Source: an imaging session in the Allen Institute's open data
# In a running mouse, strong gratings quiet most inhibitory cells in upper visual cortex

One might expect the inhibitory neurons of the cortex to work hardest when sensory input is strongest. In this mouse they did the opposite. Of 793 inhibitory cells in primary visual cortex, 88% were more active during a faint grating than during a bold one. Even a plain grey screen kept most of them busier than a bold grating did.

Two small groups stood out. One, concentrated about 300 µm deep, was shut down by fast motion and stayed more active while the animal ran. The other was excited by fast motion, but most of its rise came after the rest had already fallen.

## The circuit and the experiment

Cortical inhibition comes from several families of cells. Parvalbumin (PV) cells inhibit the cell bodies of excitatory neurons, and somatostatin (SST) cells inhibit their dendrites and other interneurons. Cells that make vasoactive intestinal peptide (VIP) mainly inhibit SST cells, which inhibit them in return. A fourth family, including neurogliaform cells, dominates layer 1. Earlier work found that VIP cells favour faint gratings, whereas SST cells favour strong ones (Millman et al., 2020, eLife). A mixed sample might therefore split into two substantial camps.

Here the calcium indicator jGCaMP8s was targeted to all inhibitory families, with nothing to tell them apart. Every family name attached to a cell below is a guess. Eight planes, each 400 µm wide and 48 to 388 µm deep, were imaged together 9.5 times a second for an hour. They run from layer 1 to roughly layer 4. Activity is given as ΔF/F, the percentage by which a cell's fluorescence exceeds its baseline.

The mouse, an eight-month-old male from a learning study, watched passively. Drifting gratings, presumably filling the screen, appeared for 2 s, in eight directions, separated by 1 s of grey. In one kind of block, contrast varied from 5% to 80% at a drift rate of 1 Hz. In the other, drift rate varied from 1 to 15 Hz at 80% contrast. Each block ran once before and once after six minutes of grey. Of 1,120 trials, 26 were left blank. Below, "faint" means 5–10% contrast, "strong" means 80%, "slow" means 1 Hz and "fast" means 8–15 Hz.

This animal was a remarkable runner. It moved for 82% of the session, at a median of 71 cm/s, and covered about 2 km. The findings mostly describe a cortex in a very active state.

## Faint gratings win at every depth

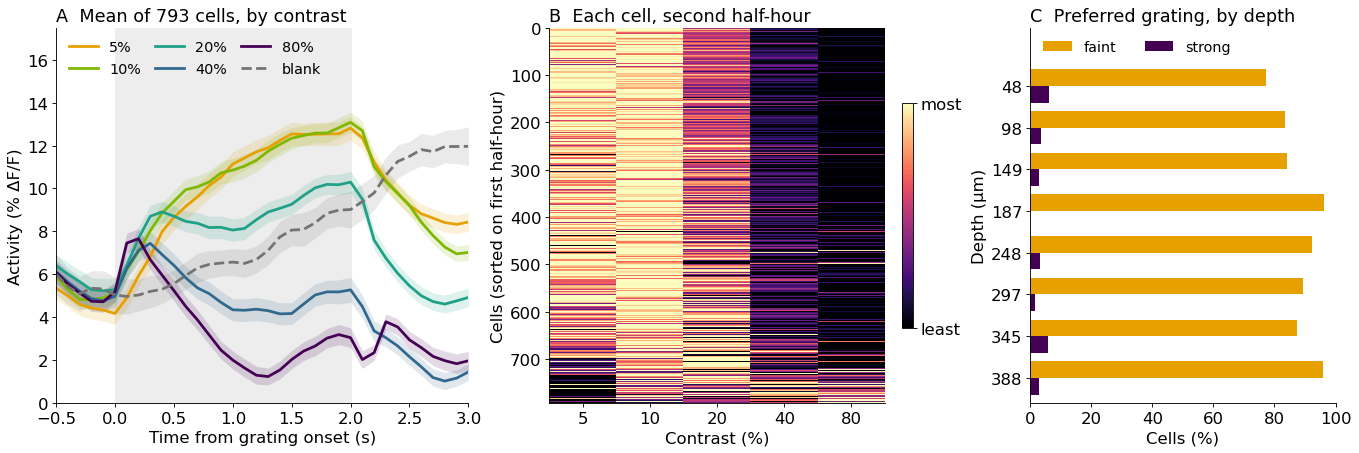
Between 0.5 and 2 s after grating onset, mean activity was 11.4% at the lowest contrast and 11.5% at the next. It then fell to 9.0%, 4.9% and 2.7% with each doubling (panel A; shading is the standard error across trials). Blank trials gave 7.3%. Faint gratings thus lifted the population above these brief blanks, and strong ones pushed it below.

In all, 697 cells significantly preferred faint to strong gratings, and only 25 preferred strong. The faint camp held 77–96% of the cells at every depth (panel C). Not all of them were actually suppressed: strong gratings left 317 cells significantly below their blank-trial level and 132 above it.

Changes in running do not explain the preference, which held in 616 cells on trials of uninterrupted running. It was weaker but present on the few trials when the mouse stood still, with 7.6% for faint against 2.7% for strong. Nor is it simply stray light from the surrounding mesh of fibres, although that mesh shared the preference. It held in 733 cells with no correction for this light, and in 575 with all of it subtracted.

VIP cells make up only about a fifth of the interneurons in layer 2/3, so they are unlikely to account for this majority. A preference usually credited to one family seems here to belong to most of the inhibitory network.

## Strong gratings excite first, then suppress

For a moment, the expected order held. A strong grating raised population activity within 0.1 s, and 350 cells showed a significant early rise. Of these, 284 went on to prefer faint gratings. The surrounding fibres shared this burst, and with all their light subtracted it remained in about 150 cells, of which about 80 later preferred faint gratings. The burst peaked by about 0.2 s and then collapsed. Responses to faint gratings built slowly, taking 0.4–0.5 s to reach half their height. They overtook the response to strong gratings at 0.25 s (95% interval, 0.21–0.29 s).

For the first tenth of a second, then, the strongest grating drives the population hardest, and something soon overrides that drive. A likely mechanism is surround suppression, by which a large, strong pattern damps the cortex's response. In a network whose recurrent excitation is held in check by inhibition, this lowers excitation and inhibition together, because interneurons lose their drive from excitatory neighbours. Such joint decreases have been measured in visual cortex (Ozeki et al., 2009; Adesnik, 2017). The sequence here fits that account, but grating size was not varied and excitatory cells were not recorded.

## A band of cells near 300 µm is shut down by fast motion

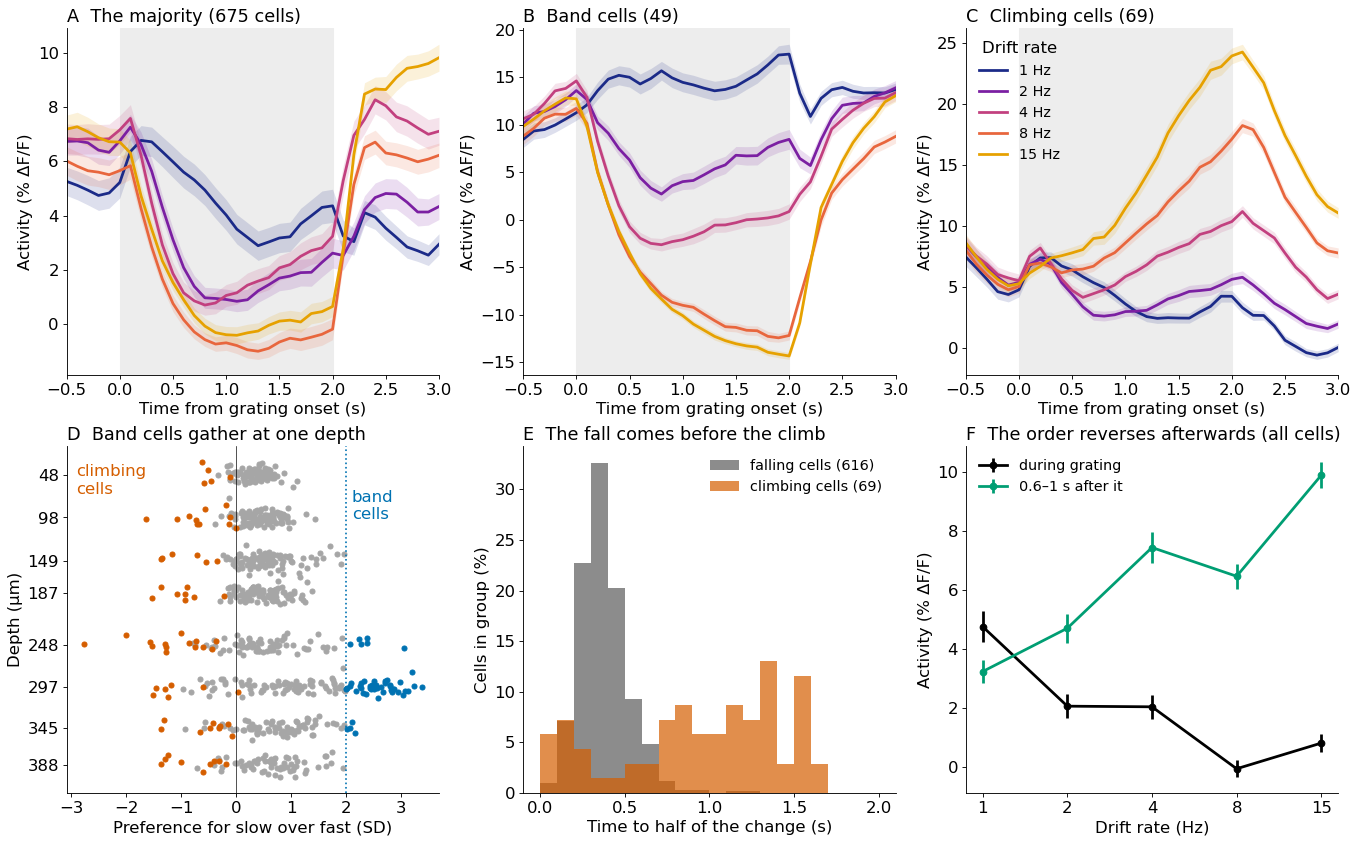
Fast gratings were the most powerful suppressors, lowering the activity of 616 cells. In the majority, most of this fall was already present at 2 Hz (panel A). But 49 cells stepped down steeply from one drift rate to the next, from 15% at 1 Hz to 6%, −1%, −10% and −11% (panel B). Fast gratings lowered them by about 22 percentage points, compared with 6 in the majority. I call them band cells, defined by slow and fast responses more than two trial-to-trial standard deviations apart.

Their location is the surprise, though it rests mainly on one plane (panel D). They made up 39 of the 122 cells at 297 µm, against 6 of 90 in the plane above and 4 of 88 in the plane below. Other planes held only weaker versions. The plane above had equally clean signals, so the upper edge is not a matter of visibility. The deeper planes were noisier, which makes the lower edge less certain. The band appeared in each half of the session separately, and it survived full subtraction of stray light. It is the far end of a continuum, not a cleanly separate class.

Band cells had slightly larger bodies than others in their plane, 12.4 against 11.6 µm across. With stimulus and running effects removed, they fluctuated more closely with each other than with those neighbours (correlations of 0.25 and 0.14). All 49 preferred faint to strong gratings.

To fall so far, these cells are probably firing steadily on a grey screen. My guess is that they are PV cells near the top of layer 4, where input from the thalamus arrives. They may be following a sustained input that fast motion switches off.

## The cells that fast motion excites mostly build up late

Another 69 cells, 9% of the total and scattered through all depths, climbed during fast gratings to beyond their response to slow ones (panel C). Of these, 59 responded best at 15 Hz, the highest rate tested. As a group they were still rising when the grating ended.

They are the obvious suspects for silencing everyone else, but their time course fits poorly (panel E). Falling cells were halfway down at a median of 0.36 s. Climbing cells, picked out by their late activity, were halfway up only at 1.05 s, and just 14 got there within half a second. Early and late climbers largely kept their order between the two halves of the session (rank correlation 0.84). A sluggish indicator is unlikely to explain the delay, since 35 of the 55 late climbers answered a slow, strong grating within 0.3 s.

Timing does not clear them entirely. Within 0.4 s of a fast grating's onset, 54 cells had already risen significantly, about 30 of them climbers.

The two sides did not trade off from trial to trial. When climbing cells were more active, so were the others (correlation 0.69, allowing for stimulus and running). Shared arousal or stray light could, however, hide a weaker opposition.

Late recruitment is typical of SST cells, whose excitatory synapses strengthen with repeated use (Stachniak et al., 2023, Journal of Neuroscience, in touch cortex). That could explain a climb that steepens with drift rate. Against this identity, 46 of the 69 preferred faint to strong gratings at 1 Hz, unlike the SST cells described before. Whatever they are, the early suppression could come from the prompt minority, from cells outside this sample, or from a loss of excitation.

## Grey is an active state, and slow gratings delay the return to it

When a grating was left out, the population did not settle. Its activity rose from 5.1% to 11.9% over the next three seconds, increasing on 25 of the 26 blank trials. During the six minutes of grey it averaged 12.7%, about the level that faint gratings reached. In that period 85% of cells were more active than during strong gratings. The one-second gap between gratings was therefore not a resting baseline. The cells were still recovering.

How quickly they recovered depended on what they had seen (panel F above). After a 15 Hz grating, the majority sprang back within 0.3 s. After a 1 Hz grating, which had suppressed them less, they stayed down. Late in the gap, activity was 9.9% after the fastest grating and 3.2% after the slowest, and 633 cells differed in this direction. In the contrast blocks the effect reached into the next trial. A faint grating yielded 8.8% after a strong one and 12.9% after another faint one. No clear trace remained two trials later.

Deep suppression with quick release, and mild suppression with slow release, suggest two processes. One may act only while the stimulus is present, and the other may be an adaptation that slow patterns produce best. Gratings can also dim fluorescence by changing blood volume (Yogesh et al., 2025, eLife). Such changes seem too slow for the quick fall and release, but could contribute to the lingering part.

VIP cells in trained mice ramp up when an expected image is omitted (Garrett et al., 2020, eLife). The rise on blank trials looks similar. Here it may need no expectation to explain it, since the cells approached the level they held through minutes of grey.

## The same grating has different effects in different company

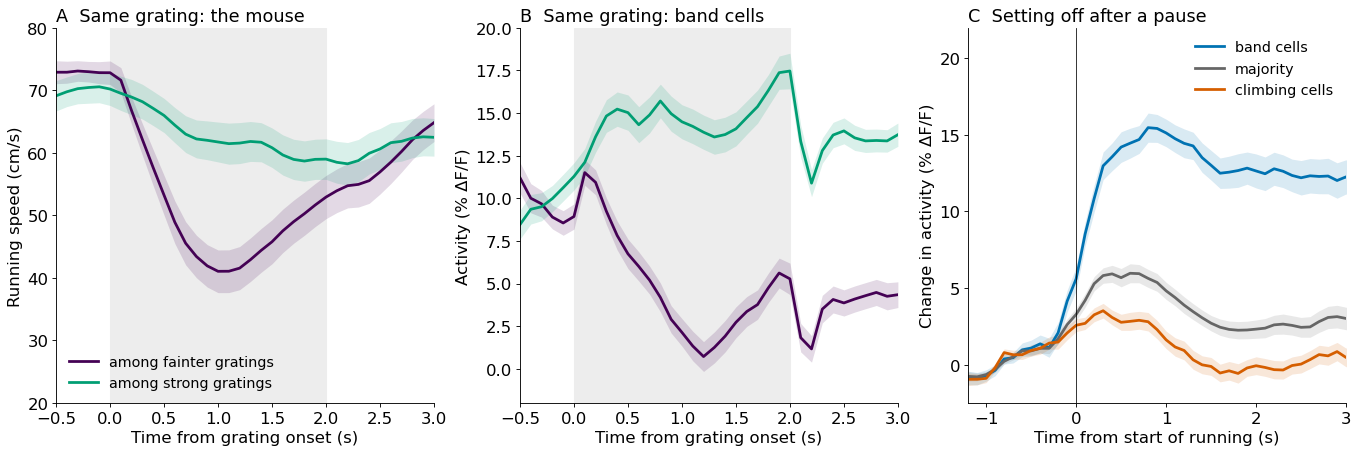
The strong 1 Hz grating appeared in both kinds of block, once among fainter gratings and once among equally strong ones. Among fainter gratings it made the mouse brake, starting about 0.2 s after onset (panel A). The running animal at least halved its speed on 60% of 81 trials. Among strong gratings it did so on 33% of 79 trials. That is close to the 24% seen with lower contrasts and the 26% seen on a grey screen. The braking returned when the contrast block was repeated, so it was not just surprise at the start of the session.

Band cells also responded differently (panel B). The grating lowered them by 5.4 points among fainter gratings and raised them by 4.7 points among strong ones, in both halves of the session. The majority of cells showed only a marginal difference.

Braking may explain much of the fall, but little of the gap between the two responses. On trials of uninterrupted running the fall shrank to 1.5 points and the rise grew to 8.0, leaving them 9.5 points apart. The change at onset also depended on where the previous grating had left the cells. On the 31 trials that followed another strong 1 Hz grating, it no longer differed reliably between blocks. The level reached was the steadier difference. Whichever grating came just before, it was 2–6% among fainter gratings and 13–17% among strong ones.

One possible mechanism is contrast adaptation over many trials, although the blocks also differed in drift rate. After many strong gratings, band cells treated 80% contrast much as they otherwise treated 20–40%, and the mouse likewise braked little more than it did for those contrasts. This does not show that the cells cause the braking. The population's early burst was the same size whether or not the animal went on to brake.

## Most cells mark the start of a run; band cells stay with it

Despite the animal's speed, vision mattered more than running. On held-out trials, contrast and drift rate predicted 43% of the variance in mean activity, and running at most 7%. Still, 471 cells were more active in fast running than at rest, and 140 were less active. The latter were commonest near the surface, making up roughly 30% of cells at 48 µm and 11% at 297 µm.

Across 74 starts from a pause, 640 cells rose (panel C). The majority gained 5.8 points and gave back more than half within about two seconds, while the mouse was still at speed. Band cells gained 14.2 points and kept 12.6, and most of the smaller rise in their neighbours at 297 µm also lasted. Climbing cells returned to where they had begun.

The brief, widespread rise could be a pulse of arousal, though stray light and changes in blood volume may add to it. Band cells seem to receive a sustained signal of locomotion, which fast motion overrides. Running raised them by 12–16 points during slow gratings but by less than one during fast ones, which argues against mere movement of the brain.

Identified PV cells also change with depth. On a grey screen, running tends to suppress them above 300 µm and excite them below it (Dipoppa et al., 2018, Neuron). That is only weak support for the guess that band cells are PV cells, since the band sits on this boundary and running also excites VIP and SST cells.

## Activity is dense and shared, and preferences hold

These cells did not signal with rare, isolated events. In the 177 with the cleanest signals, large calcium rises came about 5.5 times a minute. They lasted roughly 1.4 s and filled about a fifth of the time, or more if their tails are counted generously. They are probably bouts of faster firing, not single spikes. With stimulus and running effects removed, 95% of all cell pairs still fluctuated together, though weakly (mean correlation 0.15, or 0.11 with all stray light subtracted).

Preferences were steady over the hour. Of 661 cells that favoured faint gratings in the first half, 657 leaned the same way in the second (first figure, panel B). A typical cell's tuning correlated between halves at 0.91 for contrast and 0.90 for drift rate, about as well as between random sets of trials. Direction tuning was less repeatable, at 0.58 for faint gratings and 0.66 for strong ones once drift rate and running were allowed for. Random sets of trials agreed little better, so this reflects variable responses more than changing preferences.

Even so, the population pattern identified which of eight directions a faint grating moved in on 70% of held-out trials. Of 617 cells sensitive to that direction, 91% preferred horizontal or vertical motion over the diagonals. The front-to-back bias reported for VIP cells appeared only in part. It was the commonest preference in the second half, but the opposite direction led in the first. A bias so widely shared probably reflects common input, or eye movements, which were not measured here.

## What this suggests

In this one hour in one mouse, inhibitory cells in the upper cortex were most active when there was least to see. Strong or fast patterns lowered their activity within a few tenths of a second, and with fast patterns only about 7% of cells rose while the rest were falling. The simplest reading is that most interneurons follow the local excitatory network, which is busy during running and is damped by large, strong patterns. In other mice, excitatory cells of layer 2/3, though not deeper ones, also favoured faint gratings as a population (Millman et al., 2020). That reading predicts that small gratings would restore a preference for high contrast. Whether the band near 300 µm is a distinct cell type, and whether it exists in other mice, remains open.

